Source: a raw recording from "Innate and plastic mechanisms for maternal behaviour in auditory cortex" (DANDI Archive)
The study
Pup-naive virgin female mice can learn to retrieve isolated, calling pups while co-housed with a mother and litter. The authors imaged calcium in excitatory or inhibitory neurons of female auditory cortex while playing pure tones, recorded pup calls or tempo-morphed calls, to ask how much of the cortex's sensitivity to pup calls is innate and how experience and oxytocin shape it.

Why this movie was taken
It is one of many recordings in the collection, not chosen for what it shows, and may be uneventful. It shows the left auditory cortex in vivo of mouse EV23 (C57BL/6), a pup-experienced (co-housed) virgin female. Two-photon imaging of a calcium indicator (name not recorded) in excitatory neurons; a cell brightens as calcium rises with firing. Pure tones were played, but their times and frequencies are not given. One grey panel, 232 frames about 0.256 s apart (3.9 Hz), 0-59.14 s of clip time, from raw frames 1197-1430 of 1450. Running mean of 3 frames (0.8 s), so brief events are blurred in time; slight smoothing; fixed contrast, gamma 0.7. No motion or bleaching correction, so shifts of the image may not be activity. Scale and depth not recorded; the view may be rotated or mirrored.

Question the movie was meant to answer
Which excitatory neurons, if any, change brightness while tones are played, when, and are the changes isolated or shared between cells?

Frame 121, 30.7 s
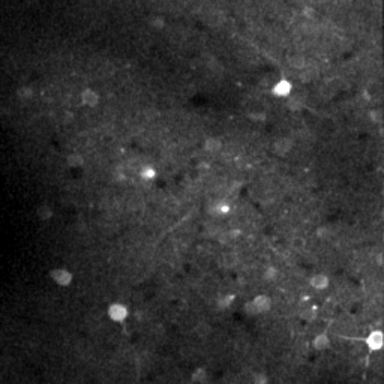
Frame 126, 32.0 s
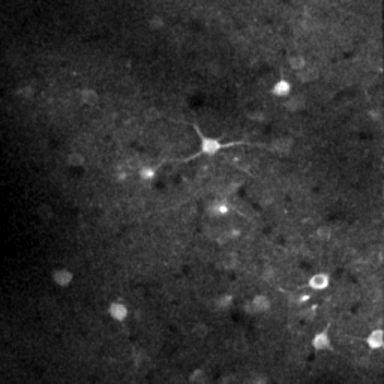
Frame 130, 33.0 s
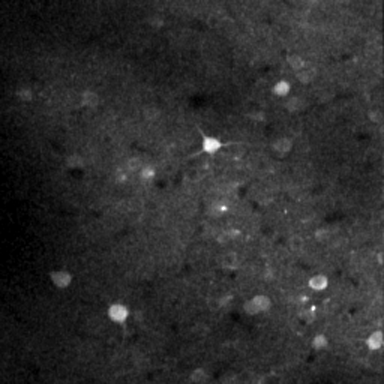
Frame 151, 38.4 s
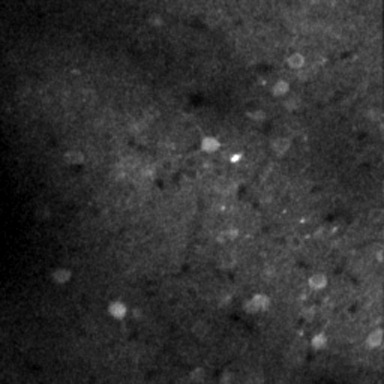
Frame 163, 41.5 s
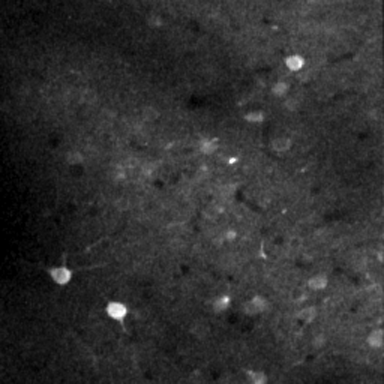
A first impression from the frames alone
One soma bursts twice to saturation but a different process lights each time. Seen: at 30.7 s this soma fills to saturation with a thin process running up and away. The thick, blunt process toward the elongated cell is not evident then or at 32.0 s. At 43.8 s the soma saturates again at almost the same lateral position. Now the thick process is strong and the thin one is not obvious. Part of the thick process was already faint at 42.0-42.2 s, before the somatic rise at 43.0 s, and a similar faint process is visible at 11.8-15.1 s with no strong somatic burst. Established: spikes usually invade several dendrites, but branch excitability and local input can make dendritic calcium branch-specific. Inference: different inputs or branch states accompanied the two bursts, and a local dendritic event may have preceded the second. A depth shift, or the thick process belonging to another cell, could also explain it.

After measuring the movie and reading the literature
Fibre lights out of step with neighbouring neuron
The outer part of a fibre that lines up with a brightly firing auditory-cortex neuron brightened four times, three of them without the neuron brightening first, and stayed dark during one of that neuron's two big bursts; whether it belongs to that neuron or to another cell cannot be decided from this movie.

What would settle this, a z-stack or static second colour showing which cell owns the process, does not exist. The dissociation is seen; its cause is not.

One of two neurons at upper right fires two saturating bursts, near 30 and 43 s. The first reader saw a different process each time. Counting corrects this: the thin upward process and a left stub each light in 2 of 2 bursts. Only the outer thick part, 40 px away, differs, lighting in 1 of 2. In the decay, with the soma unsaturated and similarly bright, it is +4 against +147.

Its timing is its own. It has four clear onsets, three without a soma rise; one starts 1.3 s before burst 2 while the soma is fading. The fourth follows the soma by about 0.5 s. Quiet regions of equal size average 0.22 such onsets, though the noisiest reached 10.

Could processing produce it? The supplied 3-frame mean blurs onsets by about a frame but applies to soma and process alike, so it cannot make a 5-frame lead; it can blur the 2-frame lag. My registration is not the source: the original display frames show the same. Display clipping hides the soma's true peak, so the second burst could have been larger than the first; the decay comparison limits this but does not remove it. Single-plane projection is the real hazard, since overlapping neurites look joined. A global plane shift is unlikely; a small local tilt is not excluded. The excerpt holds only two large bursts.

Best guess (55%): another cell's neurite in line with this cell's thin dendrite. Tip events are brightest at the far end, and nearby active neurites are common. In three other cells, near-soma dendrites lit in 8 of 8 ROI-bursts. Against this, those dendrites were nearer (22-30 px) and can fail in smaller bursts. The one far comparison, 46 px from the lower-left soma, failed in 1 of 2 large bursts and had two onsets of its own. It may be a second overlap or the same biology. The process also keeps one path in every event. A local event in the neuron's own branch therefore keeps about 33%. The upper neuron matches in only 2 of 10 rises.

In one of two other movies one cell was testable, and its dendrite repeated, 2 of 2. Branch-local events are in print (PMC6821494; PMC9233502), as is the overlap hazard (PMC6974354). The source paper could not be opened; its record mentions no dendrites. Tone times are missing, so any link to sound is untested. What remains is one unowned example.

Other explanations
(1) This soma's own distal branch with local events (the first reader's idea), about 33%. For: collinearity, continuity in burst 2, tip rise 2 frames after the soma, and BL's far process showing similar variability. Against: 3 of 4 onsets without a soma rise, flat tip in a saturating burst, brighter far end, rarity in traced L2/3 dendrites (PMC6821494).

(2) Dendrite of the upper soma, about 7%. For: a neurite heads from it toward the lower soma (f230); onset correlation 0.41, 0 of 202 circular shifts as large. Against: of 10 upper rises, only 2 (f164, f173) have a clear tip rise; the rest are 42 or less.

(3) Plane shift or tilt, about 5%. Against: whole-field structure is equally similar between all windows; stub and upward process are present both times. For: b2-b2d-ev cluster in the first mask, and the local test is weak.

(4) Glare or saturation: rejected for the tip, which is unsaturated and rises while the soma falls.

(5) Shared network or tone drive: the tip starts with a distant cell at f46-48 and f162-163, 2 of 4 events (p=0.05, uncorrected for 4 cells compared). Compatible with any owner; untestable without sound times.

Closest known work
Nearest: PMC6821494 (opened; Kerlin 2019). Simultaneous soma-dendrite calcium imaging in mouse motor cortex; soma-independent L2/3 dendritic activity rare (0.037 at the 100% threshold), higher in L5 tufts (0.15). Same: a branch bright without its reference compartment. Differs: branches there are traced and 3D motion-corrected. Left as new here: only one unowned example in a tone-exposed co-housed virgin.
PMC9233502 (opened): L2/3 tuft and basal dendrites, mouse auditory cortex; traced sister tuft branches usually alike, auditory-evoked events occasionally confined to one. Differs in tracing and compartment.
PMC6974354 (opened; Francioni 2019): L5 V1; warns that other cells' axons or dendrites may give apparent local signals in single dendrites, and excludes overlaps.
PMC8815790 (opened): false transients in somatic traces from adjacent axons and dendrites.
PMC6664352 (abstract only): review of interpreting compartment calcium.

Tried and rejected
Two different paths before and during burst 2: ridge identical to x=261, rejected. Upper soma as owner: 2 of 10 rises matched. Correlation map pointed to a distant cell; not pursued as cause. Angular halo control: peaks at the stub and upward process in both bursts, but noisy. First plane test replaced by a stricter mask. The star cell was dropped as a repeat control: only one large burst; its lower-left ROI gave +29, +26, +49 for soma +218, +652, +141. First registration attempt failed on a library argument, replaced. Peak tip-to-soma ratios not used because the soma saturates. My first draft's claim that proximal dendrites of four cells recur was narrowed to three cells.

